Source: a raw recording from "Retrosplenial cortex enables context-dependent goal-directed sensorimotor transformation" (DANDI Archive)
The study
Thirsty head-fixed mice learn to lick for water within 1 s of a 3 ms whisker deflection, but only during one of two background noises, which alternate every 20 trials; licking after a 10 ms tone is always rewarded. The authors image the left dorsal cortex to ask how context changes activity flow from sensation to movement.

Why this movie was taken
It is one of many sessions, here a calcium-insensitive control (awake mouse PB195). The marker is tdTomato, inferred; the raw file says jRGECO1a. Brightness changes are taken to reflect blood, movement or stray light, not calcium. One widefield dF/F panel through the cleared skull, single cells not resolved; anterior right, lateral up, midline along the bottom. The top right corner is outside the brain and can flicker. Pink noise (whisker rewarded). Whisker deflection 2.9 s, first lick ~3.4 s; tones 15.9 and 22.9 s, first licks ~16.3 and ~23.5 s; all three with water. Other movements are not listed. A 0-29.85 s excerpt; 15 raw frames (100 Hz) averaged per frame, about 0.15 s; smoothed; each pixel's 25th percentile subtracted; black -5.6%, white +7.7%; no haemodynamic, motion or bleaching correction here. Pixels 27.8 µm, enlarged 2x.

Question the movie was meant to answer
What brightness changes, if any, occur without a calcium indicator, where, and how are they timed relative to stimuli and licking?

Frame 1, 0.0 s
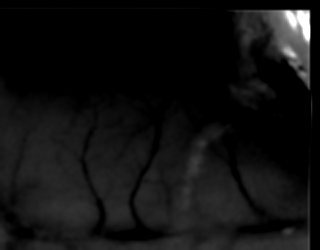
The left dorsal cortex of an awake, thirsty mouse is seen through cleared skull. Surface veins run medially across it to the superior sagittal sinus at the midline. In an indicator mouse, a whisker deflection would excite barrel cortex, and activity would then spread to motor areas and drive licking, with retrosplenial cortex along the posterior midline helping to apply the context rule. Here the neurons are taken to carry tdTomato, which does not sense calcium, so spiking cannot change its brightness directly. Activity can still act indirectly: arterioles dilate over about a second, and the added haemoglobin absorbs excitation and emitted light. Licking and postural movements can also shift the brain or change blood flow.

Pink noise is on, so whisker deflections are rewarded, but the first comes only at 2.9 s. Already nearly the whole cortex sits below its own baseline, with lateral cortex under the display floor and medial cortex less depressed. The veins and sinus stand out darker than the tissue between them, which probably reflects deoxygenated venous blood. A curved anteromedial strip is brighter than its surroundings instead; if it is an artery, it is probably narrowed and holds less absorbing haemoglobin, which argues against a cortex-wide excess of blood. Blood alone would not explain the strong lateral dimming, so posture or illumination probably contributes, and one frame cannot separate these.

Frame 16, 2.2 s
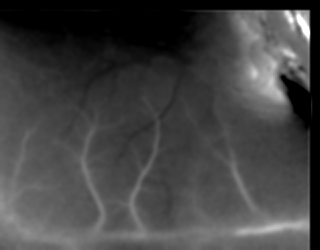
Better-oxygenated blood is probably washing through the cortical veins, before any stimulus. The large veins switch from darker to brighter than the surrounding tissue. The anterior and middle veins turn by about 0.8 s; in the posterior vein the switch travels from the lateral to the medial end in about 0.3 s, over roughly 3 mm, and the sinus follows by about 1.5 s. That order matches venous drainage, and the speed is plausible for blood flow. Deoxyhaemoglobin absorbs red tdTomato emission more than oxyhaemoglobin does, so replacing it would brighten the veins.

The curved anteromedial strip, probably an artery, loses about two thirds of its brightness by 1.7 s as the veins brighten, as expected if it widens and feeds the surge. A second tree, branching in from the lateral side, stays dark; these are probably pial arteries too. The trigger is unknown: spontaneous arousal, movement or a change in breathing could do it. Tissue brightens broadly, with medial cortex slightly past its peak by 2.2 s while lateral cortex stays near the display floor. The abrupt early brightening at the anterolateral edge may be movement or stray light.

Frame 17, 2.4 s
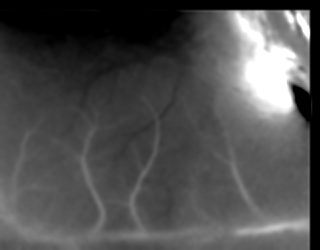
The mouse probably makes a brief face or body movement here, about half a second before the whisker deflection, so this is not a sensory response or a reaction to reward. The border at the anterolateral edge of the brain brightens beyond the display ceiling in one 0.15 s step, while the adjoining dark gap shrinks and changes shape. Skin or other tissue near the eye may be shifting and letting in or reflecting more light. Arteriolar dilation develops more slowly and should follow vessels, but this patch ignores the vascular tree. tdTomato cannot report a burst of spikes.

A weaker brightening fades into neighbouring frontal cortex, as scattered light would, and could mimic premovement activity in an indicator mouse. The veins and sinus hold their positions, arguing against a large shift of the whole brain. The veins stay bright and the lateral arteries dark, so the blood pattern persists, with slightly weaker venous contrast. This strengthens the earlier suggestion of movement or stray light at this edge.

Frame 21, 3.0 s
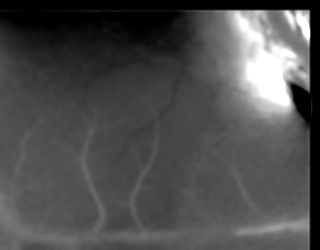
The surge of better-oxygenated blood is probably fading, and the whisker deflection at 2.9 s adds no visible response yet. The anterior vein loses most of its contrast and its lateral end disappears, while fine tributaries of the other veins blur into the tissue. The sinus remains bright, as expected if fresher blood clears from upstream branches before the collecting vessel. The presumed arteries are also less dark, perhaps because they are narrowing again. This fading begins before the deflection, so it cannot be a response to it.

By 3.0 s barrel cortex shows no distinct bright spot. In an indicator mouse, a calcium response would usually begin within this time, so its absence fits a calcium-insensitive marker; a blood response would be too slow to judge.

The anterolateral patch enlarges, holds until 2.9 s, then shrinks in one step as the dark gap reshapes. Face tissue is probably shifting again, either ending the earlier movement or reacting to the deflection; one coincidence cannot decide. The glow in neighbouring frontal cortex weakens with it, supporting scattered light.

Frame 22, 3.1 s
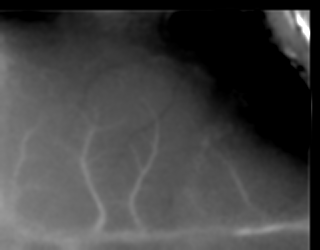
The mouse probably starts a larger face or jaw movement, after the whisker deflection and just before the first recorded lick at about 3.4 s. In one 0.15 s step the bright anterolateral patch vanishes and a broad band over the adjoining frontal cortex falls below the display floor. Its straight, oblique front crosses vessels, so neither neurons nor dilating arterioles explain it well. Shifting face tissue probably removes stray light or shades this edge. In an indicator mouse, this could pass for frontal inhibition before licking.

Posterior, medial and lateral cortex brightens by about 1–2 percentage points in the same step, probably because the movement also redistributes light or tilts the brain a little. Barrel cortex still shows no separate spot.

The main veins keep their course and sharpen slightly, with small paired light and dark edges along them, so the brain probably shifts a little. The sharpening is much smaller than the contrast already lost since 2.2 s, and the anterior vein does not regain its lateral end. Oxygenated blood is therefore probably still clearing from the veins, with movement adding a small flicker.

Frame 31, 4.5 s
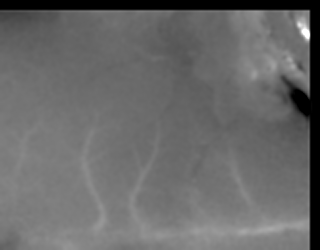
The mouse is probably licking through much of this interval, and its face and jaw movements still account best for the largest changes. The frontal shadow spreads and most of the cortex dims by 3.3 s, just before the first recorded lick at about 3.4 s. By 3.6 s the cortex has rebrightened and the shadow is retreating toward the anterolateral edge. This rapid reversal across vascular territories fits tissue shading the light and shifting back, not blood filling and draining.

The cortex does not return to its earlier level, however. At 4.5 s it is about 2–4 percentage points brighter than at 3.0 s, most of all laterally, where it had been close to the display floor. A new brain or head posture probably changed the lighting, because the rise is fast and crosses vessels; reduced blood volume could contribute.

At 4.5 s the edge brightens again, with a patchy glow over adjoining frontal cortex. The veins, sharp at 3.9–4.1 s, lose contrast together with their tributaries and the laterally branching arteries, so a small tilt or focus change probably blurs the vessels, though changing blood oxygenation could contribute. Barrel cortex shows no separate dimming 1.6 s after the deflection, when a local blood response could be emerging; movement could hide a weak one.

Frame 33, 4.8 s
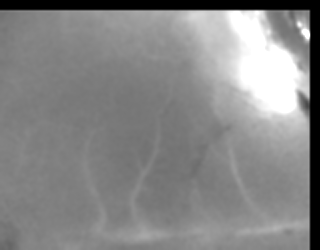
The mouse probably makes another strong face or jaw movement, about 1.4 s after its first recorded lick; whether this is continued licking, swallowing or grooming cannot be told. The anterolateral edge brightens patchily, then within 0.3 s of the last note merges into one patch beyond the display ceiling, as the adjoining dark gap narrows to a sliver. The glow fades smoothly into frontal cortex, again fitting scattered light. In an indicator mouse it could be mistaken for frontal activation during licking. Blood is an unlikely cause, because dilating arterioles would dim this tissue more slowly.

The vessels now change in opposite ways. The two posterior veins fade, while the anterior vein brightens slightly and a dark branch, probably an artery, emerges beside its lateral end, on the course of the strip that was bright at 0.0 s. A change of focus should blur all vessels alike, so dilation of this artery, sending fresher blood into the anterior territory, probably contributes, perhaps with a small brain tilt.

Lateral and tongue/jaw cortex brightens by about 1.3–2.4 percentage points from 4.5 s, but central cortex, including barrel cortex, gains only about 0.5. This broad gradient fits added light at the edges better than a local barrel response 1.9 s after the deflection.

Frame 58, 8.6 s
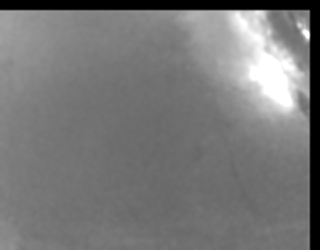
A second surge of better-oxygenated blood probably passes through part of the cortex about 2 s after the first lick, then drains away. By 5.4 s the middle and anterior veins and the sinus brighten again while the presumed artery darkens, as expected if it dilates and holds more absorbing haemoglobin. The posterior vein does not join and keeps fading, so its territory is probably left out. The venous contrast then fades over about 2 s, the middle vein outlasting the others and the artery lingering until about 8 s. By 8.6 s the anterior vein is faintly darker than its surroundings, so its blood has probably lost the extra oxygen.

This slow, opposite change in artery and veins makes blood a better explanation than brain tilt. Tissue brightens broadly with the surge, with no barrel-centred focus, fitting licking or arousal better than the whisker input, though one trial cannot separate them.

The anterolateral glow peaks at 5.4–6.0 s, then shrinks unevenly as the dark gap reopens, partly closes and reopens, so face tissue is probably still shifting.

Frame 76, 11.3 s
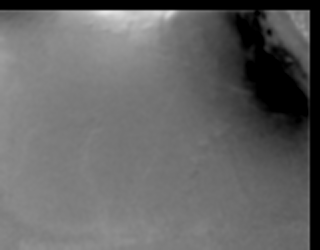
A third, weaker surge of better-oxygenated blood probably passes through the cortex, this time with no stimulus near it. The presumed artery darkens from 9.0 s, then the veins and sinus brighten by 9.9 s, the veins to about a third of the contrast of the second surge. The anterior vein has turned from dark to bright, and this contrast is mostly gone by 10.8 s. That order fits arterial dilation followed by venous drainage. A surge without a nearby trial weakens my linking of the second one to licking. Spontaneous arousal or slow vessel oscillation could produce both, though the small size and quick fade leave room for a contribution from movement.

The mouse then probably makes a strong face or body movement. After the anterolateral glow collapses and returns around 9.4 s, it collapses again at about 11.0 s, as the anterior and middle veins briefly turn dark. That edge falls below the display floor by 11.3 s, while the lateral edge brightens past the ceiling. Opposite changes at two borders fit shifting tissue or a tilt. The frontal shadow resembles the one before the first lick, so it need not signal a stimulus response.

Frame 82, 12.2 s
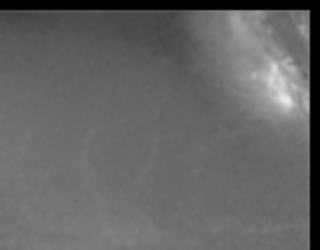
The mouse probably holds, then reverses, the strong face or body movement that began before 11.3 s, with no stimulus near it. The anterolateral shadow widens over frontal cortex until about 11.7 s, then collapses within 0.3 s and turns into a bright patch by 12.2 s. The lateral border does the reverse, losing its glow and ending darker than central cortex. This swap supports tissue shifting or the brain tilting, and is too fast for arterioles.

The veins brighten together in one step at 11.6 s, while the sinus gains almost no contrast, then fade as the shadow retreats. They show no upstream-to-downstream order, and the presumed artery does not visibly darken, so displacement or refocusing explains this better than another surge of oxygenated blood. Brief paired light and dark edges along anterior vessels also suggest displacement. Venous brightening alone is therefore weaker evidence for a surge than my earlier notes implied.

The cortex then dims broadly, probably as lighting or position changes, though added blood volume could contribute.

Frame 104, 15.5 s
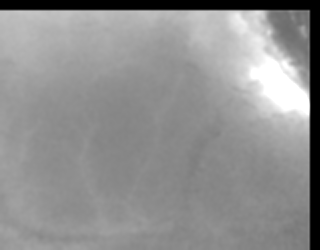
Deoxygenated blood probably sweeps through the cortical veins, then a fresh oxygenated surge begins before the 15.9 s tone. The veins turn from faintly bright to dark by 12.8 s, while the anterior sinus stays bright until it darkens by 13.2 s. The anterior vein clears first, the others by about 14.8 s, and the posterior sinus last. That upstream-to-downstream order, lacking at 11.6 s, favours blood flow over displacement.

The presumed artery is faintly bright around 13.8 s, then dark by 15.5 s as the veins rebrighten. This reversal supports an artery that narrows, slowing flow so that tissue extracts more oxygen, then dilates. The trigger is unseen; constriction after the earlier movement or a breathing change is possible.

Cortex brightens broadly by 15.5 s, least in its centre, so neither change is a tone response. Part of the rise comes in single steps at 14.9 and 15.3 s, when the anterolateral glow shrinks, almost vanishing at 15.3 s before it returns. In the second step the veins brighten and the artery darkens too, so movement probably adds to the slower blood cycle. Before that, from 12.3 to 14.7 s, the glow stays saturated while the veins darken and clear, fitting a separate source in shifting face tissue.

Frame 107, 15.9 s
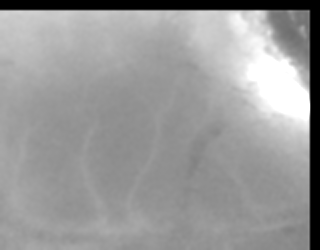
The oxygenated surge that began before 15.5 s is probably now reaching most of the venous system, still ahead of any possible response to the 15.9 s tone. The two posterior veins and the middle vein brighten progressively, and the anterior vein and the anterior sinus appear together by 15.8 s. The posterior sinus loses most of its dark strip last, as expected if fresher blood is displacing deoxygenated blood downstream. The presumed artery stays dark and stands out more, consistent with continued dilation. Cortex brightens broadly with the veins, with no focus in auditory or frontal areas.

The anterolateral glow does something different: it expands in one step at 15.6 s toward the dark gap, then holds. Face tissue probably shifts slightly, and a small tilt could help explain why the anterior vein and sinus appear together. In an indicator mouse, this rising baseline could be mistaken for anticipation of the tone, or inflate the apparent tone response.

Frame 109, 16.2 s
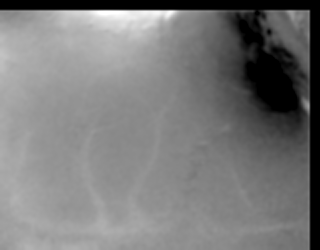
The mouse probably makes a strong face or jaw movement between the 15.9 s tone and its first recorded lick at about 16.3 s. The anterolateral glow collapses by 16.1 s, leaving a sliver at the edge, and by 16.2 s a shadow below the display floor spreads a gradient over frontal cortex. The lateral border meanwhile brightens past the ceiling, the same opposition seen at 11.3 s, which fits shifting tissue or a tilt rather than blood.

A frontal shadow also preceded the first lick after the whisker deflection, so preparing to lick is a likelier shared cause than either sense, although a startle to the tone is possible. In an indicator mouse, the pair could pass for frontal inhibition and lateral sensory activation.

The veins keep their course, but the presumed artery loses its darkness within 0.3 s, and small paired light and dark edges appear along it. Displacement explains this better than constriction, so its darkness is weaker evidence of dilation than I implied at 15.9 s.

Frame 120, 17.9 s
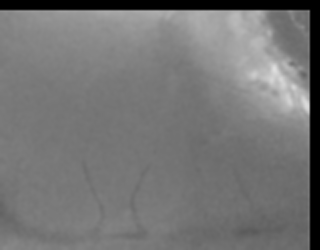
Darker, probably deoxygenated blood now replaces the oxygenated surge in the cortical veins, about 1–2 s after the tone and first lick. The bright veins fade by 17.1 s as the whole cortex dims. The anterior vein then turns dark, the other two main veins follow by 17.6 s, and segments of the sinus darken by 17.9 s as the anterior vein is already fading. This branch-to-sinus order resembles the reversal at 12.8 s, which also followed strong movement. Movement may briefly constrict arteries, alter breathing or raise venous pressure; added blood volume could contribute to the dimming. No dimming centres on auditory cortex, but an indicator mouse might appear to show suppression after licking.

The mouse is probably still licking or moving its face. The frontal shadow retreats unevenly over about a second while the lateral glow weakens, then becomes a patchy bright edge by 17.9 s. Its return during the venous darkening again points to shifting tissue rather than blood.

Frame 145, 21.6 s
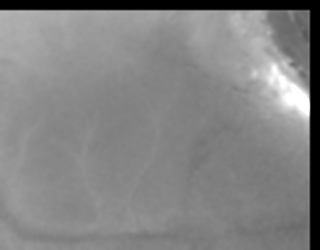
Deoxygenated blood probably lingers in the cortical veins for about 3 s, then a fresh oxygenated surge begins by 21.6 s, over a second before the 22.9 s tone. The posterior vein and sinus are darkest near 18.8 s. The anterior vein, clear by 18.0 s and then faintly bright, darkens again with the middle vein by 20.4 s, so drainage territories probably fall out of step. By 21.6 s the posterior and middle veins are faintly bright while the sinus stays dark, again fitting upstream-to-downstream replacement.

The presumed artery is dark from about 18.6 to 19.5 s, while the anterior vein is faintly bright. It loses that darkness by 20.4–20.9 s as this vein darkens, and is dark again by 21.3 s. This pairing fits an artery that dilates, narrows and dilates again, with the anterior territory following it. Tissue dims until about 20.6 s, then brightens broadly. Much of the rise comes in one step at 21.3 s, when the veins brighten and the artery darkens together, so movement probably contributes. In an indicator mouse the rise could again be mistaken for anticipation.

The anterolateral glow saturates by 18.3 s, holds through 20.4 s and collapses by 21.0 s, just before that step. Face tissue probably shifts, holds and shifts back.

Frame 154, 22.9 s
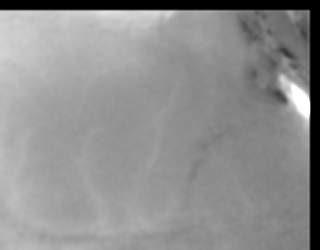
A new oxygenated surge probably continues through the veins before the 22.9 s tone. By 21.9 s the posterior and middle veins brighten, the presumed artery darkens, and the sinus loses its anterior dark stretch, with a fainter dark strip left posteriorly. Arterial dilation with faster venous washout fits this. However, the veins lose most of their contrast by 22.6 s, as the anterolateral glow swells and the artery weakens slightly. At about 22.8 s veins and artery sharpen in one 0.15 s step while the cortex brightens by about 1 percentage point. That is too fast for blood and begins at or just before the tone, so movement or refocusing probably modulates the surge; brief bright flecks on the anterior sinus agree.

The mouse then probably moves its face or body strongly around tone onset. At 22.9 s the glow collapses to a sliver, dark spots appear beside it, and the lateral border brightens past the ceiling. This opposition also followed the first tone, but now precedes the first lick by about 0.6 s. Startle therefore becomes more plausible than I allowed at 16.2 s, although the glow was already shrinking by 22.8 s, so movement may have begun before the tone.

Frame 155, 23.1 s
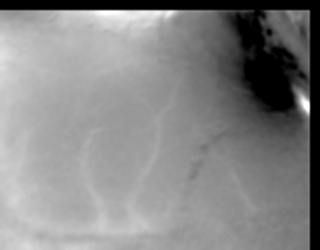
The mouse probably makes, or continues, a strong face or jaw movement about 0.2 s after the tone and 0.4 s before its first recorded lick at about 23.5 s. In one 0.15 s step the anterolateral border falls below the display floor, the glow shrinks to a small remnant, and shading grades smoothly into frontal cortex across vessels. Posterior and lateral cortex brightens at the same time, again fitting shifted tissue or a tilt.

The middle, anterior and one posterior vein sharpen together, without branch-to-sinus order, while a light edge appears beside the still-dark presumed artery. Displacement or refocusing explains this better than blood flow, although oxygenated blood from the ongoing surge probably supplies the underlying contrast.

A frontal shadow has now followed all three stimuli by about 0.2–0.3 s and preceded every first lick. Startle and lick preparation both remain possible; a shadow also appeared without a stimulus at 11.3 s. In an indicator mouse, averaging such trials could produce false frontal inhibition.

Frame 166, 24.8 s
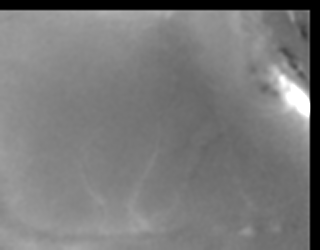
The oxygenated surge probably peaks and then drains around the first lick at about 23.5 s. The main veins are brightest at 23.4–23.7 s and stay bright through 24.3 s, although the frontal shadow deepens at 23.4 s and largely collapses by 23.7 s. Because the venous signal outlasts the shadow, blood contributes more to the sharpening at 23.1 s than I allowed. The veins then fade, and by 24.8 s the posterior and middle ones remain mainly near the sinus, fitting upstream-to-downstream clearance.

Cortex dims broadly from about 23.6 s, close to the first lick, losing roughly 1–4 percentage points by 24.8 s, most in medial cortex and with no auditory focus. A similar dimming ran from about 16.2 to 17.4 s, around the first lick after the first tone. Rising blood volume or deoxygenation after movement could cause this, and it would mimic post-lick suppression in an indicator mouse. The presumed artery becomes fainter rather than darker, so dilation is not clearly supported.

The anterolateral glow expands between 24.4 and 24.8 s as flecks appear on the anterior sinus, so the face probably shifts again.

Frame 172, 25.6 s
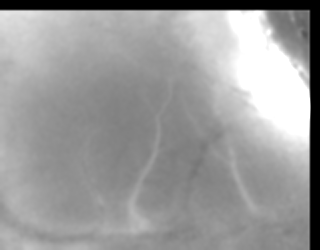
A new oxygenated surge probably reaches the middle and anterior veins about 2 s after the first lick, while the posterior vein lags. At 25.1–25.2 s the lateral end of the middle vein and most of the posterior vein are dark, so some deoxygenated blood probably passes first. The anterior vein then brightens from 25.2 s and the middle vein fills along its length by 25.5 s, as the presumed artery darkens again, consistent with dilation. The posterior vein only loses its darkness by 25.6 s. Its paired light and dark edges, and the speed of these reversals, leave room for a small displacement.

The mouse probably also makes a strong face movement: the anterolateral glow swells in one step at 25.5 s, after the anterior vein has started to brighten, so stray light alone does not explain the veins. Lateral cortex brightens with it rather than oppositely, favouring added light over the tilt seen earlier. In an indicator mouse, this could pass for frontal activation after reward.

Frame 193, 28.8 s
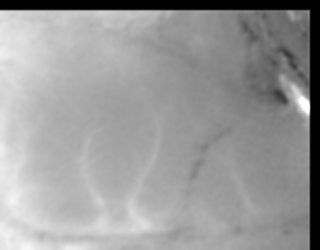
The oxygenated surge probably fills the remaining veins, then gives way to deoxygenated blood within about 2 s. By 26.7 s the posterior vein has joined the others, the sinus brightens and the presumed artery is at its darkest, consistent with dilation. Tissue peaks with them, at about 3–7% above baseline and highest near the posterior midline, with no stimulus for almost 4 s; the anterolateral glow is also largest then, so stray light probably adds to it. The anterior vein fades first and the anterior sinus outlasts it. By 28.2 s the veins are dark, the anterior one most strongly, and the artery keeps only about a third of its contrast as the whole cortex dims. This reversal supports blood flow, though added blood volume could also dim the tissue.

By 28.8 s the mouse has probably made another strong face or body movement. The long-lasting anterolateral glow collapses to a sliver beside dark spots, while posterior and lateral cortex brightens. All three veins return to bright and the artery sharpens within 0.6 s, so displacement or refocusing probably contributes, perhaps alongside a new surge. This resembles 22.9 s but comes almost 6 s after the last tone, so that pattern is weaker evidence for startle than I suggested.

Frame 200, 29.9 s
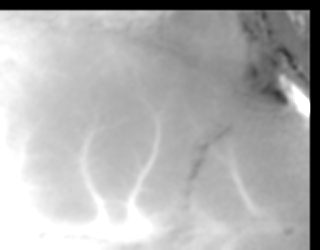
An oxygenated surge is probably under way with no stimulus near it. The main veins stay bright while the frontal lighting reverses twice, and the sinus loses its long dark strip by 29.4 s. That upstream-to-downstream order, with the presumed artery still dark, gives blood a larger share of the 28.8 s rebrightening than I allowed.

The mouse meanwhile probably makes another strong face or body movement. A frontal shadow deepens below the display floor by 29.1 s as the lateral border brightens, then gives way to a saturated anterolateral glow at 29.6 s, which shrinks by 29.9 s. A shadow this strong, 6 s after the last tone, confirms that it is not specific to stimuli; unlisted licking remains possible.

In the last 0.15 s, posterior and medial cortex jumps past the ceiling, across vessels. Movement or stray light fits this speed better than blood, though its persistence cannot be checked. In an indicator mouse, it could pass for retrosplenial activation.

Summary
Neurons here probably carry tdTomato, which cannot report spikes, so blood, movement and stray light account for the changes. Dilating arteries should dim, while better-oxygenated blood should brighten draining veins because it absorbs less red emission. At 0.0 s most of the cortex is below baseline, with dark veins and sinus; a curved strip is relatively bright where the presumed artery later appears dark, so an initially narrowed artery is likely. The veins brighten from lateral to medial before the sinus by about 1.5 s. Further probable oxygenated surges follow around 5.4, 10, 15.5–16, 21.6–24, 25.5–27 and 29 s, and are very unequal: the one near 10 s is about a third as strong as the one at 5.4 s. Veins turn dark between several of them, around 13, 17.6–21 and 28.2 s. Between 3.0 and 4.5 s, as the mouse starts licking, the cortex also rises by about 2–4 percentage points and does not return to its early darkness, probably a change of posture or lighting. Superimposed changes within 0.15–0.3 s cross vessels: frontal shadows, anterolateral glow and lateral brightening, probably from face or body movement. Posterior and medial cortex jumps past the ceiling at 29.9 s.

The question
The movie answers partly. Large changes clearly occur, often several percent and up to about 7% near the posterior midline. Vessel-patterned changes develop over seconds, without visible foci in barrel or auditory areas; barrel cortex departs from its surround by only about 0.2 percentage points after the deflection, as the frontal shadow passes. Rises that begin before the tones (by 15.5 and 22.8 s) cannot be tone responses. Broad dimming starts close to the first lick after each tone and lasts about 1 s (16.2–17.4 and 23.6–24.8 s), whereas the whisker trial is followed by brightening. Fast frontal shadows appear about 0.2–0.3 s after all three stimuli and before each first lick (3.1, 16.2 and 23.1 s), but also without stimuli at 11.3 and 29.1 s. Three rewarded trials, no unrewarded comparison and no movement record cannot separate stimulus, licking and arousal, or exclude small local responses. Marker identity is inferred.

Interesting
1. The presumed artery and veins change oppositely: bright strip with dark veins at 0.0 s, dark artery with bright veins at 22.9 and 29.9 s, and a correlation near −0.8 with the middle and anterior veins after 3.75 s. Another session from this mouse, with no recorded lick responses, shows the same opposition. Surges recur irregularly, about every 3–8 s, so spontaneous vasomotion or arousal could drive them. Moderately sure of a vascular component, less of its cause. Test: two-wavelength reflectance, arterial diameter imaging, pupil and breathing records.

2. Drainage territories often fall out of step. The posterior vein fades while the middle and anterior ones brighten at 5.4 s; the anterior vein clears first at about 14 and 18 s, then darkens again by 20.4 s, when the presumed artery has lost its darkness. Territories may differ in arterial supply, transit time or local oxygen use. Low to moderate confidence, because displacement alters vessel contrast. Test: registered imaging with flow measurements in each vein.

3. Frontal shadow with lateral brightening (11.3, 16.2 and 29.1 s) could reflect a repeated facial posture shared by licking and spontaneous movement. The vessel edges shift in a similar direction during the shadows, so the brain probably moves too; licking and chewing are known to move it (PMC12119086). Shadows also precede first licks in two other control mice, but follow some whisker deflections with no lick response, so licking is not required. Confident that it is not blood alone; unsure of the movement. Test: synchronized face video, jaw muscle recording and light shielding around the eye.

